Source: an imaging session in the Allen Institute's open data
# Motor cortex cells switch on and off within minutes while the rewarded neuron shows no learning

For 19 minutes a mouse earned water with the activity of one neuron in its motor cortex. That neuron was the only cell the apparatus listened to, so it was the obvious place for learning to show. Its response did not strengthen, and the mouse did not get faster.

A few other cells in the same patch of cortex changed a great deal. One fell almost silent at trial 14, just as another took up its part of the trial. A third began answering the start cue at trial 23. A fourth became ten times more active at trial 39 and from then on marked the start of licking. None of this improved performance. After the task, each of the three newcomers fired closely with the rewarded neuron for a while.

This is one session in one mouse, and each named cell below is a single example. It shows how quickly the set of active cells in upper motor cortex can turn over during a repeated task.

## The circuit and the experiment

Layer 2/3 of primary motor cortex receives input from sensory cortex, frontal cortex and thalamus. Its excitatory cells contact one another and drive the layer 5 cells that project to the brainstem and spinal cord. Most of them fire rarely.

Here, 30 hand-picked excitatory cells were followed 125 µm below the surface, in a field about 0.8 mm wide, in a four-month-old male. They carried the calcium indicator jGCaMP8s and were imaged 19 times a second. Activity is given as ΔF/F, the percentage rise in brightness over a cell's baseline. A "large transient" is a rise above 80% once the signal shared by the whole field is subtracted, and probably reflects a run of spikes.

Each trial began with a water port withdrawing and a sound cue. Whenever the chosen cell, the conditioned neuron, was brighter than a fixed threshold, the port stepped closer. If it covered 6 mm within 10 seconds, a lick released water. The next trial waited until the neuron was quiet. There were 88 trials, with about 5 minutes of rest imaged before them and 17 minutes after, in three periods. The mouse's earlier training is not documented.

The rig also issued a light command of about two seconds after every trial. The middle rest period afterwards contained 31 imaging blackouts of similar length, probably for light stimulation. The target of that light is undocumented.

In this task, mice typically improve over tens of trials, and the conditioned neuron gains more activity than the cells around it (Daie et al., 2026, bioRxiv preprint). This session did not follow that pattern.

## 1. A few cells carried most of the large transients, and they kept changing

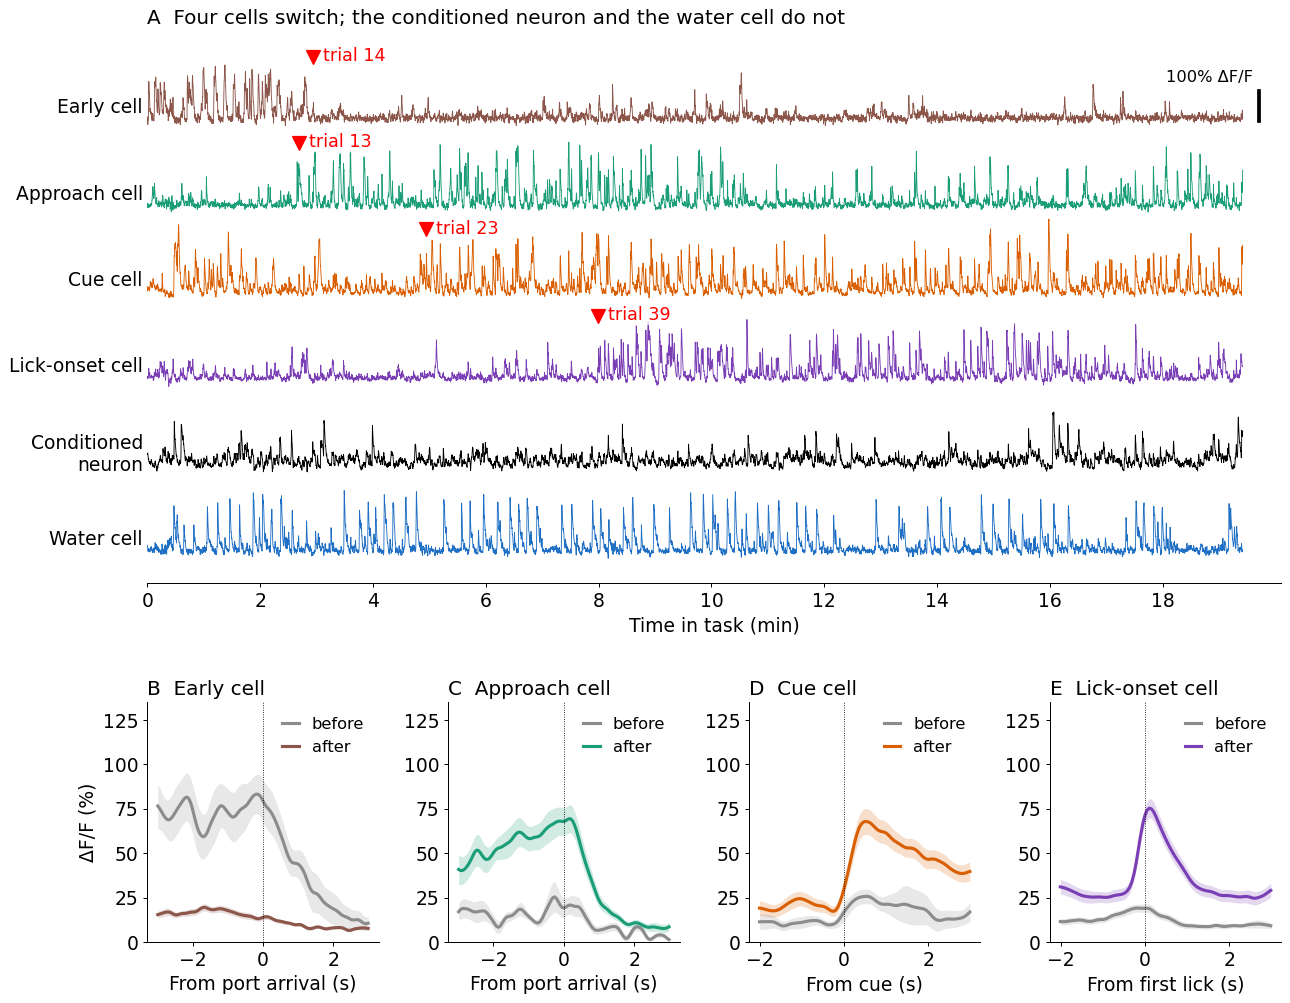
*A: six cells across the whole task. B–E: mean activity before and after each switch, with standard errors. In C, "after" ends at trial 52.*

Activity was sparse. The median cell produced one large transient every two minutes, and six cells produced 67% of all 752, or about half if smaller events are counted. Five of those six changed their rate over the session by more than shuffled trial orders allow (each p ≤ 0.002). The quieter cells fired too seldom to judge.

The **early cell** fired most while the port approached, about half as often between trials, and stopped for drinking. It was already active in the last minute of rest before the task. It made 8.8 large transients a minute through trial 13 and 0.7 a minute afterwards. It stayed that quiet through the later rest.

The **approach cell** did the reverse at almost the same moment. It rose from 1.1 to 8.1 transients a minute at about trial 13, with much the same timing within the trial as the cell that had just dropped out. After trial 52 it settled to 3.3 a minute.

The **cue cell** changed when it fired. At first its large transients were scattered evenly through trials and pauses. It gave a clear response to none of the 21 cues before trial 23. It then answered nine cues in a row, and 33 of the last 66 in all. It may respond to the port's withdrawal, which preceded the sound by 0.2 seconds.

The **lick-onset cell** jumped from 0.75 to 7.3 transients a minute at trial 39. Its response at the start of unrewarded licking bouts grew from 5% to 49%, and at rewarded bouts from 2% to 34%. The mouse had been licking all along, but now this cell took part.

The fifth cell was active during drinking. It faded from 5.3 to 1.5 transients a minute after trial 55, although the mouse still made 15 licks in the three seconds after each reward.

The early and lick-onset cells changed most sharply. A single step explains 68% and 42% of their trial-to-trial variation, against 31% and 18% for a steady drift. The best fit for each is a change within one trial, though a transition over several trials cannot be excluded.

Cells slipping in or out of focus is an unlikely explanation. Across the four switches, baseline brightness changed by about 10% or less and depth by about a micrometre or less, while three of the event rates changed 7- to 13-fold. The cue cell's switch did coincide with a lasting one-micrometre step in depth. But it had lain at that same depth in trials 2–8 without answering the cue, and it made transients of up to 230% before its switch.

Two mechanisms are plausible, and both are guesses. The mouse may have changed its posture or paw movements, handing the work to cells tuned to the new movement. The paired switch at trials 13 and 14 fits this, and a change of posture could also explain the step in depth at trial 23.

Alternatively, the cells' own synapses or excitability changed. In the hippocampus, one unusually large calcium event can give a cell a new response (Dorian et al., 2026, Nature Communications). That signature was not seen here. The newcomers' first transients at the switch measured 106–152%, close to their later medians of 124–129%.

## 2. The conditioned neuron succeeded without learning

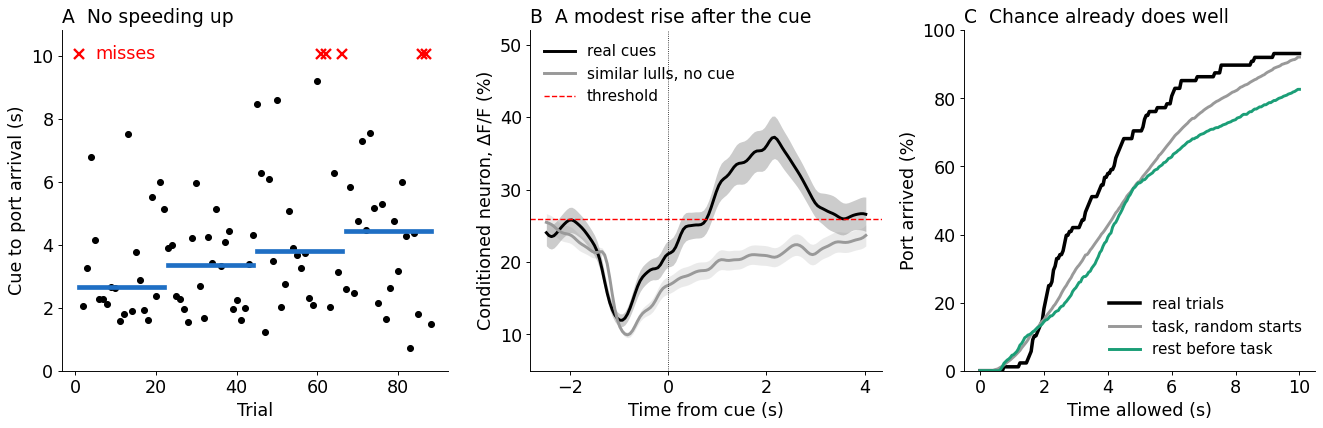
*A: time to bring the port in, with medians in blue. B: the neuron around real cues and around comparable quiet moments. C: real trials, compared with what the neuron's activity would have achieved at other times. The rest curve covers only the first, in-focus stretch.*

The neuron brought the port in on 82 of 88 trials, including every trial from 2 to 60. The median time was 2.6 seconds in the first quarter of the session, then 3.4, 3.8 and 4.4 seconds, a slowing that could be chance (p = 0.08). Its activity in the last second before arrival showed no trend (rank correlation −0.03).

The task asked little of it. Its signal lay above threshold 45% of the time, and only 12 of the 82 successes involved a large transient. Had trials begun at random moments, the same activity would have succeeded 92% of the time. Even its resting activity before the task would have succeeded 83% of the time while the cell was in focus. A focus shift of about 3 µm cut that to 8%, leaving about 50% for that rest period as a whole.

The neuron did respond to the trial. It climbed from 19% just before the cue to 33% one to two seconds later. Some rebound is expected, because trials start only after a lull, but similar lulls without a cue were followed by a rise of only 6 points. Starting at the cue brought the port in about 0.9 seconds sooner than starting at random (p < 0.002). This advantage was already present in the first quarter and was gone in the last.

Measured brain displacement accounts for at most 2 points of the rise, and removing the field's shared fluctuations leaves success unchanged. Fast flicker did help, including a 7–8 Hz ripple that is probably tissue movement. Without fluctuations faster than 4 Hz, success would have been about 75%.

A plausible reason for the lack of learning is that existing, modest activity already cleared a low bar. Stronger firing would have won few extra rewards. The mouse showed no sign of losing its thirst, and licked as promptly and about as much in the last quarter as in the first.

## 3. One cell reported water, nearly all or none

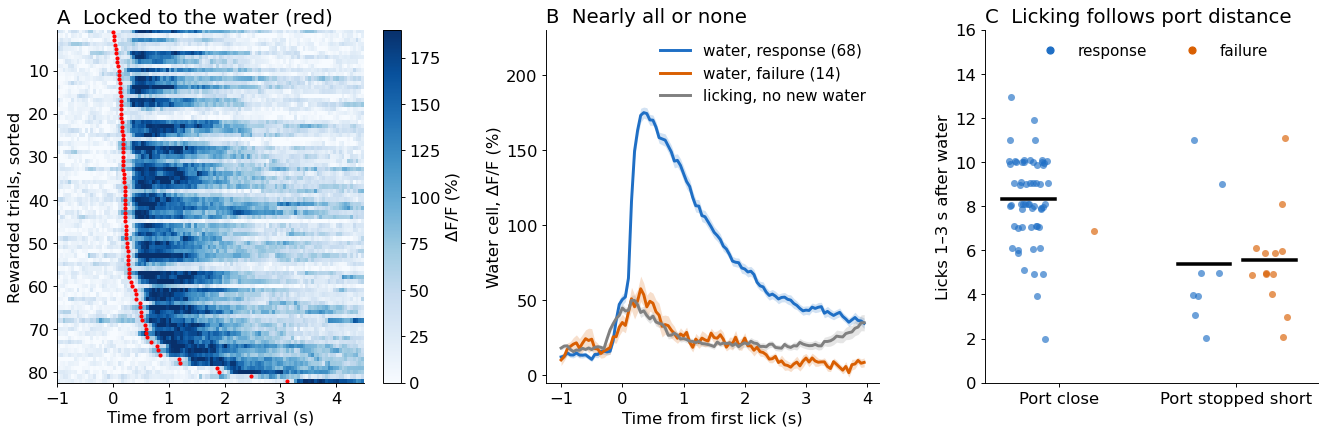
*A: every rewarded trial, sorted by the delay between the port's arrival and water. B: the cell's responses and failures. C: later licking, split by where the port stopped. Each dot is one reward and bars are means.*

The one stable cell among the six most active was the **water cell**. It responded to 68 of 82 rewards with a stereotyped rise of about 140%, and half of those responses lay between 130% and 161%. It was halfway up 0.15 seconds after the valve opened. When the mouse was slow to lick, the cell waited too, so it was not signalling the port's arrival.

Licking alone did not drive it. Only 4 of 72 licking bouts without fresh water drew a response. Dry bouts that began as briskly as rewarded ones gave a median of 19%, against 138% with water.

On 14 rewards the cell largely failed, and these failures depended on a fraction of a millimetre. Once within reach, the port usually took at least one more step towards the mouth. On 21 rewards it did not, and stayed about 0.7 mm farther away. The cell failed on 13 of those 21, but on only 1 of the other 61 (p < 0.0001).

Failures also went with a short drink, but the port's distance accounts for this. From one to three seconds after water, the mouse made 8.3 licks at a close port and 5.5 at one that had stopped short. At the short position it made no difference whether the cell had fired, with 5.4 licks after a response and 5.5 after a failure.

The cell probably follows how well the tongue meets the drop, through touch or through the mouth movement that takes the water in. Tongue contacts were briefer on failures, at 56 against 71 milliseconds. The valve opened on those trials too, so its click alone does not explain the response.

Reward responses are known in motor cortex, where pyramidal cells habituate to reward over a week of conditioning (Lee et al., 2022, eLife). Within this one session, the water cell did not weaken over 82 rewards (rank correlation −0.05).

## 4. Field-wide bursts filled most of the rest and stopped for the cue and for licking

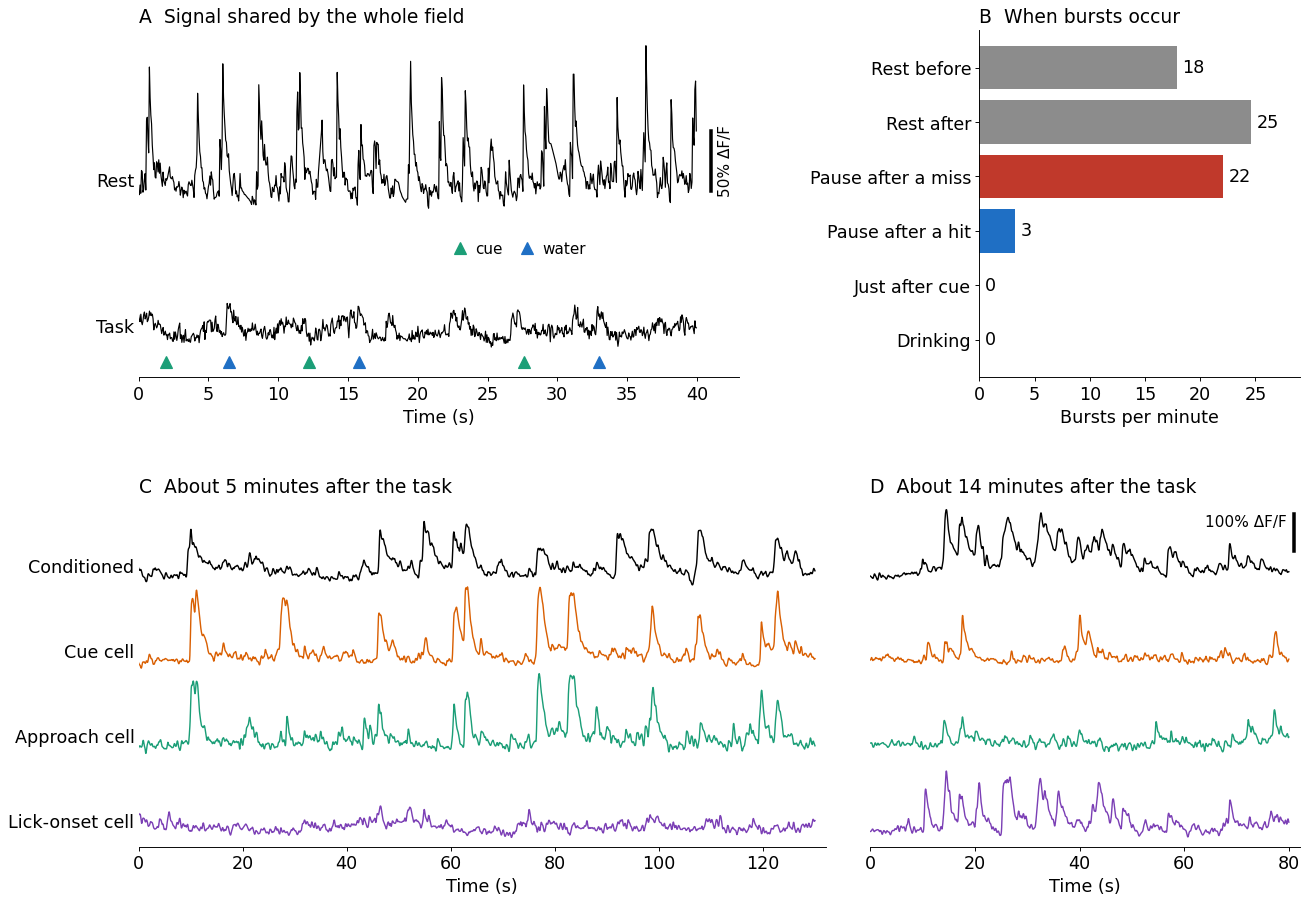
*A: 40 seconds of the shared signal at rest and in the task. B: burst rates; about half of the bursts after misses come from the first trial. C, D: selected episodes after the task, with the shared signal removed.*

At rest the whole field flashed together 18 to 25 times a minute. Here a burst means a rise of at least 30 points in the median cell within 0.15 seconds. A typical one raised brightness by about 50 points and lifted 29 of the 30 cells. A second surge often followed 150–200 milliseconds later.

Bursts fell to half size in about 0.25 seconds, against 0.8 seconds for the large transients of single cells. Much of their light therefore probably comes from the mesh of axons and dendrites around the cell bodies, and they do not show that every cell spiked. At rest they occurred when the brain was stiller than average, which argues against a movement artefact.

During the task the rate fell to 5 a minute, and the mean correlation between cells dropped from 0.31–0.43 to 0.19. No burst occurred from 0.2 to 1.2 seconds after any cue, where about 7 were expected. None occurred from 0.3 to 2.3 seconds after any reward, where about 14 were expected. Water was not required, since the first second of dry licking bouts held 2 bursts where 11 were expected. During drinking, 18 of the 30 cells were reliably dimmer than their average, largely through the shared signal, and only three were brighter.

Bursts also all but vanished for the last 95 seconds of rest before the task, just as the water cell gave five large transients. No behaviour was logged then, but the mouse may have been given water by hand.

Quiet wakefulness is known to bring large, slow voltage swings to motor cortex neurons, and movement suppresses them (Schiemann et al., 2015, Cell Reports). The bursts may be the optical counterpart, shut off by thalamic and neuromodulatory drive when the mouse attends or licks. They were not purely a sign of idling, however. About half of those in the task came in the 0.6 seconds before a licking bout, moments that made up only 11% of the time.

Some indicator-expressing mouse lines show brief, widespread epileptiform events (Steinmetz et al., 2017, eNeuro). Without electrical recording, that possibility remains open for this mouse.

## 5. One trial left little mark on the next

One trial's speed did not predict the next one's (rank correlation −0.02). The size of one water response predicted neither the next response nor the next trial's speed.

In lick-free pauses after a success, bursts ran at 3 a minute, and after a miss at 22 a minute. The second figure rests on only 17 bursts. About half of them followed the first trial, before the mouse had licked at all, and without that trial the rate is 14 a minute. Pauses after misses also lay much further from the last drink. The cortex may simply drift back to its resting state when water stops coming, whatever the outcome.

One result goes against reading bursts simply as disengagement. The 26 trials with a burst in the four seconds before the cue were faster than the other 61, at 2.1 against 3.9 seconds (p = 0.005). The effect was not significant for the largest bursts alone and should be treated as a lead. Some bursts within the task may mark the mouse getting ready to act.

## 6. Afterwards, the newcomers took turns firing with the conditioned neuron

During the task the three newcomers were already among the conditioned neuron's six closest partners, but the ties were loose, with correlations of 0.12–0.15 once the shared signal is removed. At rest afterwards, the neuron made large transients about twice as often as in the task. In the first six minutes, the cue cell and the approach cell were its two closest partners among all 29 cells, at 0.53 and 0.43 (panel C above). The median cell lay at −0.02. They joined 7 and 8 of its 16 large transients, where chance would give about 2.

These two cells had also grown together. Their correlation with each other was −0.08 before the task and near zero through trial 22. It reached 0.33 over trials 23–38, about 0.46 for the remaining trials, and 0.71 in the rest that followed. Both cells were then more than four times as active as before the task.

Their tie to the conditioned neuron did not last, falling to about 0.2 and 0.1 in the next two rest periods. The lick-onset cell, nearly silent and uncorrelated in the first period, became its closest partner instead, at 0.68 and 0.70. The first of these figures comes from the period with the blackouts. The second comes from one episode of under a minute (panel D), after which the correlation was about 0.1. Their earlier independence shows that they are two separate cells.

Motor cortex is known to reactivate task-related groups of cells during sleep after training (Ramanathan et al., 2015, PLoS Biology). It is tempting to read these episodes as a newly formed group firing on its own, but three things urge caution. The conditioned neuron made only six large transients before the task, so the baseline is thin. In one stretch of that baseline it already correlated with the cue cell at 0.48. And in the first rest after the task, its transients came with about 40% more brain movement than average. The mouse may simply have been repeating movements that engage these cells.

## What the session suggests

Three kinds of activity shared this small patch of cortex. A field-wide signal tracked whether the mouse was resting, starting a trial or licking. A water signal in one cell held steady throughout, provided the port came close enough. And a handful of strongly active cells entered and left the task, some within a trial or a few, without any gain in performance.

A change in a cell's task response over one session is therefore not by itself evidence that the animal has improved. One guess is that such turnover supplies the variation that reward selects from when a task is hard. Here nearly every trial paid, so there was little to select.

Body movements and pupil size were not available, so the cause of the switches remains open. The light commands after each trial may also have influenced the changes described here.

